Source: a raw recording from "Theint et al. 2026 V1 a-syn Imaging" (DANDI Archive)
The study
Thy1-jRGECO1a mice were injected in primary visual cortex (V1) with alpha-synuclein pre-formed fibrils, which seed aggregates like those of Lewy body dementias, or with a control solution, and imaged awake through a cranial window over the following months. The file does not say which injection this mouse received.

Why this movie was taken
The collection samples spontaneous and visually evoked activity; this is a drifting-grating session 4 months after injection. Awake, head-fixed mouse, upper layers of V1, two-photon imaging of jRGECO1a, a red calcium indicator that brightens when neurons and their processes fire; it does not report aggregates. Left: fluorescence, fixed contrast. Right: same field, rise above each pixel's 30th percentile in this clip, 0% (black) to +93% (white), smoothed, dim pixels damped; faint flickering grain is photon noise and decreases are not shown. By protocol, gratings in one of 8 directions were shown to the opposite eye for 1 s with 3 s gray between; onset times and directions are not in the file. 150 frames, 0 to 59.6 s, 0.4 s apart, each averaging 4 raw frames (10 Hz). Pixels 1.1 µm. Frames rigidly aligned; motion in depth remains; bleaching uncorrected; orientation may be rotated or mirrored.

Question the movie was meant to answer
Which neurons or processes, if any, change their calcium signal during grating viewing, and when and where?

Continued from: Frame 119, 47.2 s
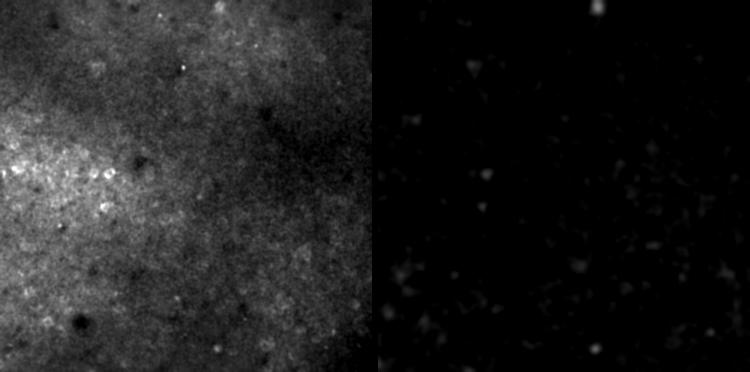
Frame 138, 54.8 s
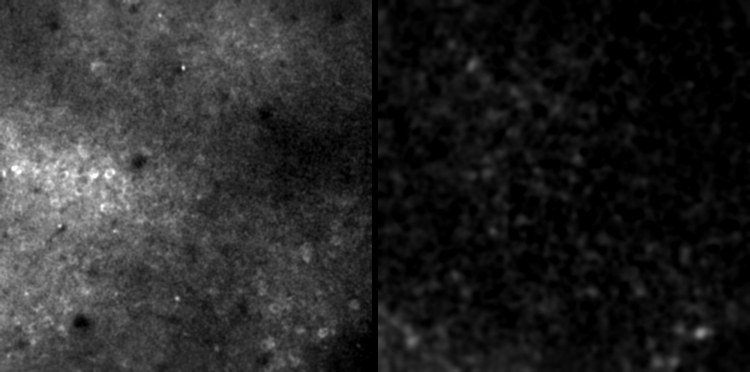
The network keeps alternating between weak shared input and near-silence, with scattered firing and no large volley. At 48.4–48.8 s neuropil lifts, mostly in the upper field, with only a few active pyramidal neurons. At 49.6 s the field is about 13% below baseline while many rings remain visible, so this pause is probably partly real. A second lift at 50.4 s, about 4 s after that at 46.4–46.8 s, is strongest in the lower field, and several lower-field somata stay bright at 51.2 s as neuropil falls, so local firing outlasts the pooled input. Nearly everything drops out again at 51.6–52.0 s.

The soma beside the lower round vessel offers the cleanest case: its ring is already present at 49.6 s and is much brighter in place at 52.4 s, probably after a spike burst. By 53.6 s it is quiet, and a soma beside the upper round vessel is by far the strongest, again over mainly upper-field neuropil. That cell is quiet again by 54.8 s, leaving diffuse neuropil and a far lower-field cell.

Upper-field lifts near 48.4 and 53.6 s thus precede lower-field ones near 50.4 and 54.8 s, so each cycle may contain two steps that cannot both be grating onsets. Changing outlines suggest continued depth motion.

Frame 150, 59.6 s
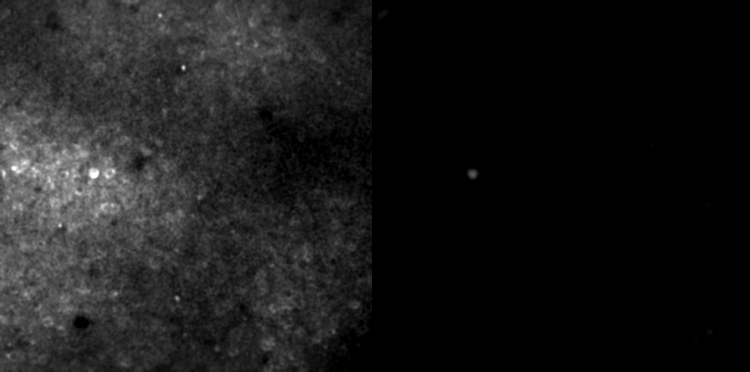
Shared input returns once more, and the network ends almost silent except for one pyramidal neuron. Activity is near baseline at 55.6 s, then an upper-field soma and three lower-field somata fire at 56.4 s over weak neuropil. Different lower-edge cells lead at 57.2 and 58.0 s, each probably after a short spike burst. By 58.8 s neuropil is raised across the field with many modestly active somata, 4.0 s after the diffuse signal at 54.8 s, again suiting the grating cycle.

By 59.6 s only a bright-neuropil soma remains elevated, in a field that has dropped well below baseline, 4.0 s after the quiet at 55.6 s. It was a ring here at 54.8 s and is bright in place at 58.8 s, so it probably keeps spiking. The field-wide dimming, with a sharper vessel profile, suggests that depth motion may exaggerate the silence.

Over the minute, sparse, changing sets of neurons fire around neuropil rises and troughs that recur every 4.0 s, the protocol's grating interval. The gratings are therefore the likely pacemaker. Without onset times, which part of the cycle is the grating, and how much comes through arousal or stimulus-locked movement, cannot be settled, and no synuclein effect can be inferred.

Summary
Pyramidal neurons in upper V1 report spike-driven calcium through jRGECO1a in their somata, while the neuropil pools signal from many dendrites and axons. Over the minute, sparse, changing sets of neurons fired around neuropil rises that recur every 4.0 s. On average each cycle has two steps: a small rise of about 4% across the field, then a larger one 1.6–2 s later, about 14% in the lowest part of the field but only 6% in the uppermost, followed by an abrupt trough. Troughs fell near 11.6, 19.6, 27.6, 35.6, 39.6, 43.6–44.0, 47.6, 51.6, 55.6 and 59.6 s. The largest volleys came at 2.4, 5.6, 14.8, 22.0–22.8 and 30.4–31.6 s; later rises, such as 38.8, 42.8 and 46.4 s, were weaker. Bright somatic transients typically fell to about 40% within 0.4 s, as brief bursts followed by calcium clearance would, but some cells stayed lit for seconds. Cell outlines also changed, so depth motion probably exaggerates some changes.

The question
The movie answers this partly. The 4.0 s rhythm matches the protocol's grating interval and is the strongest period in the field signal. About a third of the 134 brightest spots, mostly somata, follow it, whereas almost none follow neighbouring periods. Thirty rise in at least 12 of 15 cycles for roughly a second, near 2.4–3.2 s, 6.4–7.2 s and every 4 s after, including one member of the bright-neuropil pair; fourteen do the opposite. The same rhythm is strongest in another session of this mouse and in one other mouse, and weaker in a third. Gratings therefore probably pace the activity. Which part of the cycle is the grating, each cell's direction tuning, and any synuclein effect remain unknown without onset times, directions and treatment.

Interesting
1. An ensemble seems to reactivate. Nine cells, including the mid-field pair, the soma below it and a bright-neuropil soma, fired around 14.8–18 s and again around 31.6–34.8 s, about twice the overlap expected by chance. Reactivated ensembles are known in V1 (PMC8376248); a repeated direction or running could also explain it. Confidence is moderate; stimulus and treadmill records would test it.

2. The cycle may mix calcium with movement. Cells that rise in nearly every cycle, whatever the direction, could be broadly tuned, driven by arousal, or brought into focus by a movement locked to the grating. Far more places brighten than dim, their size varies between cycles and the field does not shift sideways, which favours calcium, but a tiny punctum also recurs. Confidence is moderate; an inert co-label and volumetric imaging would separate them.

3. Neuropil and somata can dissociate. Neuropil rose with few bright somata at 10.0, 26.4–26.8 and 45.6 s, while at 31.6 s many somata were bright as upper-field neuropil fell. Inhibition or tuning could gate the conversion of input to spiking. Confidence is moderate, because depth motion affects somata more.

